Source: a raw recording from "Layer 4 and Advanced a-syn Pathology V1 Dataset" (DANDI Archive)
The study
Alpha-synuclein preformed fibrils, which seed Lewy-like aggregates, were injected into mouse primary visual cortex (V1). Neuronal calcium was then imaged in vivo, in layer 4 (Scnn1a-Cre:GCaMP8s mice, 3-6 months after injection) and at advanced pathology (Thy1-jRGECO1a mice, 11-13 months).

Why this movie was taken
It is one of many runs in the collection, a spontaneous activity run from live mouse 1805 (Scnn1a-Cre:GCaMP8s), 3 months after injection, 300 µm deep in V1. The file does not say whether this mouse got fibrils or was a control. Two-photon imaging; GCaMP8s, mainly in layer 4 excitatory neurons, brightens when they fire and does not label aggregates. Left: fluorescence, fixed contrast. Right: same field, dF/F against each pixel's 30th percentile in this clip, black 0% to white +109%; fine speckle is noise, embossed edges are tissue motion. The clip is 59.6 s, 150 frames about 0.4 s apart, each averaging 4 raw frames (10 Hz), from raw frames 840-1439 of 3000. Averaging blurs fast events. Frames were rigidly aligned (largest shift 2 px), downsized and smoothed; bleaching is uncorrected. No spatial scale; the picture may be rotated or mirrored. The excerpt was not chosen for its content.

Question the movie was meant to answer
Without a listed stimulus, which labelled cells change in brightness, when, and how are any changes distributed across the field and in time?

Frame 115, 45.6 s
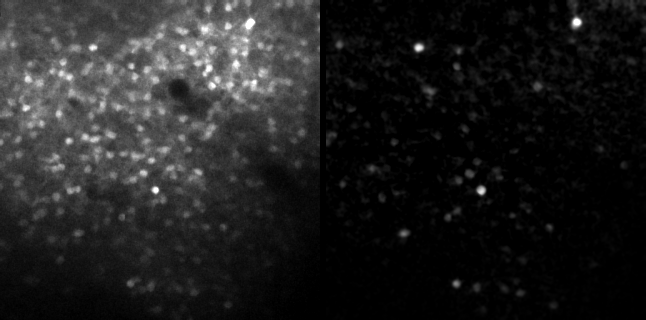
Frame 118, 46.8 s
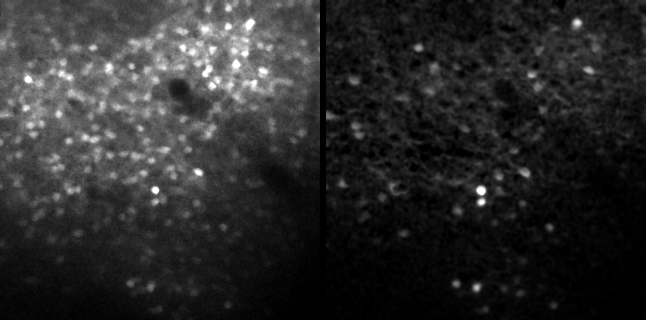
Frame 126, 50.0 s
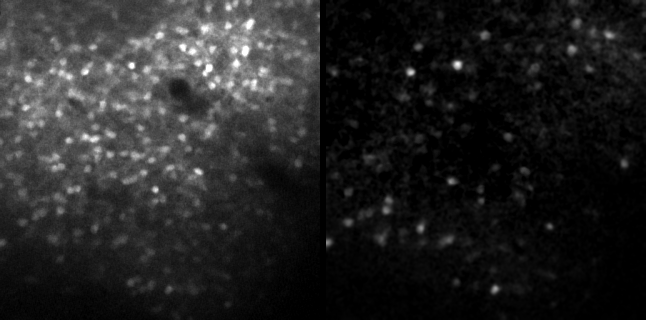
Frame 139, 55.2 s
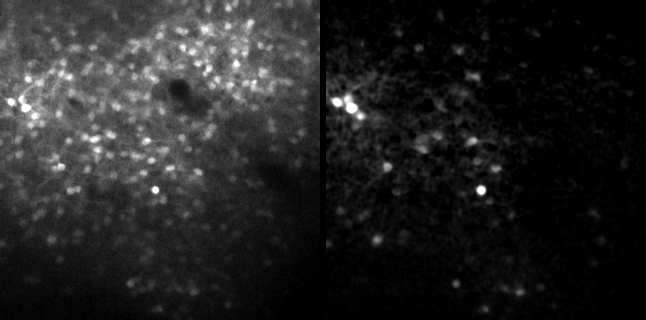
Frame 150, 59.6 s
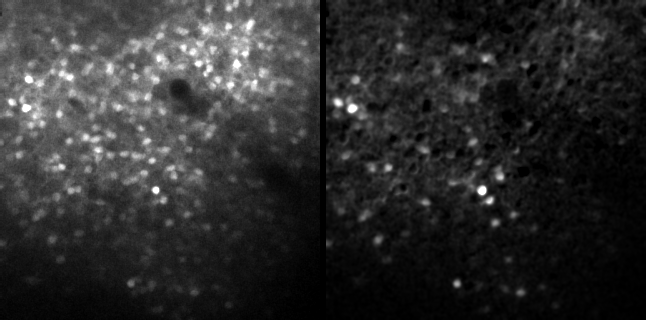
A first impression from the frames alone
The edge burst has a faint precursor and involves neurons arranged in a line. Seen: a weak oblique trail is visible at 50.8 s, four faint bodies along the same line at 52.4 s, one strong member at 54.4 s, and four intense members by 55.2 to 56.0 s. Most of them were inconspicuous earlier in the sheets. The slow lead of several seconds and the linear layout are not explained in the notes. Inference: gradual local drive crossing threshold, recurrent recruitment, or shared innervation; the alignment may follow a vessel or simple packing.

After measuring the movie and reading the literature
Neighbouring neurons stirred together before bursting
In one minute of film from a mouse's visual cortex, three of five neighbouring nerve cells brightened faintly together, and about four seconds later two of those three, with two others, lit up strongly; this was seen once, its cause is untested, and the row shape may be chance.

First, what could not be tested: whether the same cells do this again in the full run, what drives them, and whether synuclein is involved. This is one event in one minute.

The faint trail is real. Five separate cell bodies, A to E, lie at the field edge. At 50.8 s, 3 of 5 (A, D, E) stepped up together by about 0.2 dF/F above local neuropil, while B and C hardly changed. Only 2 of 245 other local groups match this in any frame, and 0 of 1,717 random connected chains do. At 52.4 s A rose again; as a group step that is ordinary (68 of 245). C then burst alone at 54.0-54.4 s, and A, B and D within one 0.4 s frame at 55.2 s, unmatched by 0 of 245 groups.

Artefacts are a poor account. A sub-pixel shift does fall at 50.8 s and regressing it out weakens the step, but the step survives and similar shifts elsewhere give none. C's lone burst did not carry D or E, so one bright cell bleeding outward fails. Peaks are clipped, and four-frame averaging hides any order under 0.4 s.

The first reader's picture needs narrowing. The rise is mostly stepwise. Only A and D both step early and burst; E steps but does not burst, B bursts without a precursor, and C bursts first on its own. The line is not evidence: 8% of random five-cell groups, and 31% for four, are as elongated. The burst is not purely local: 10 of 13 cells recruited then lie 69-265 px away. And elsewhere only 6 of 37 strong steps had a precursor.

What biology fits? Before the burst the five cells fluctuated together at r of about 0.3, against 0.03-0.04 for typical local groups; 0 to 5 of 251 other groups equal that. Without high-pass filtering some groups exceed it. A loosely coactive local group is the best reading, at about 0.6. Whether the cause is shared input or mutual excitation is inference; firing one cell in V1 drives few others, which leans towards shared input, and local recruitment by ensembles is known. The nearest paper, on layer 2/3, finds weak correlation falling with distance and no fine-scale clustering; what is left as new is a single layer 4-targeted example.

Against a wider claim: 0 of 5 other movies show a compact burst, one being too dim to test; position shuffling yields one such triplet in 4-9% of shuffles; nearby-pair counts were null. No paper with these data was found.

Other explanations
1. Chance coincidence picked post hoc. For: one event, 4-9% of position shuffles, null pair counts. Against: precursor and correlation counts. About 0.2.

2. Focus or motion. For: a 0.25-0.4 px registration change falls exactly at frame 128, and shift regression lowers the group's z from 4.8 to 3.4. Against: 10 testable frames with the most similar shifts gave no matching A, D, E step (all at or below 1.7 z); neighbours G and J did not step. Axial motion was not measured directly. About 0.1 for the precursor, under 0.05 for the burst.

3. Bleed-through or neuropil. For: cells are 10-13 px apart; one isolated burst has a halo of about 12% of its centre at 6-12 px, which could supply some of the small B and C rises. Against: A, D, E step without C, and C bursting did not carry D or E. Under 0.05 as the whole account.

4. Gradual ramp to threshold. Against: steps, and C and E break the rule. A at frames 132-138 does show a plateau and slow rise (0.40 to 0.68), so it is not excluded for A. About 0.05.

5. Vessel or lineage row: alignment is not significant; no stain. Untested.

6. Synuclein-related hyperactivity: injection status and inclusions unknown. Untestable here.

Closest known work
Nearest: PMC6557841 (opened, passages). Awake mouse V1 L2/3 pyramidal cells: weak spontaneous correlation (mean 0.14), a skewed minority of strong pairs, falling with distance, "no apparent fine-scale clustering". Same: spontaneous correlation in V1. Left as new: one compact group in a layer 4-targeted line, with a faint co-step before a burst; n = 1.

PMC10774145 (opened, passages): stimulated V1 ensembles activate cells within 30 um and suppress those beyond. Same: local recruitment. Differs: imposed stimulation; our scale is unknown.

PMC5911487 (opened, passages): driving one L2/3 or L4 cell reliably activates under 1% of L2/3 cells within about 200 um. Differs: layer 4 followers not measured.

PMC8376248 (opened, passages): coactive ensembles at rest in V1 L2/3. Differs: passages read do not treat compact groups or precursors.

PMC8643497 (opened, passages): fibril-seeded mice, S1 L2/3 at 9 months: more activity, pairwise correlation unchanged when stationary, raised during whisking. Differs: area, layer, seeding site and age.

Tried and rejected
A first correlation (r 0.55-0.61) fitted nuisance terms over the burst as well and leaked it into earlier frames; discarded and redone on pre-burst frames. Null p values printed for movies with zero events in a check are meaningless and unused. Pair counts at 18 px were null. Four of the five halo reference cells in a check were unusable; only cell L served as a control. Line alignment was rejected as evidence. A general precursor before strong steps was tested: 6 of 37 outside the row against 7.9% of random windows, too few to claim a rule.

Processing: averaging four raw frames hides onset order under 0.4 s and could merge sequential onsets into the joint step at 55.2 s. The 30th-percentile right panel hides sub-baseline values, but the steps are present in the left panel. Projection does not apply (single plane), though axial shifts are uncorrected. The clip covers 60 s of a 300 s run and stops while the cells are still bright, so recurrence and the decay are unseen.

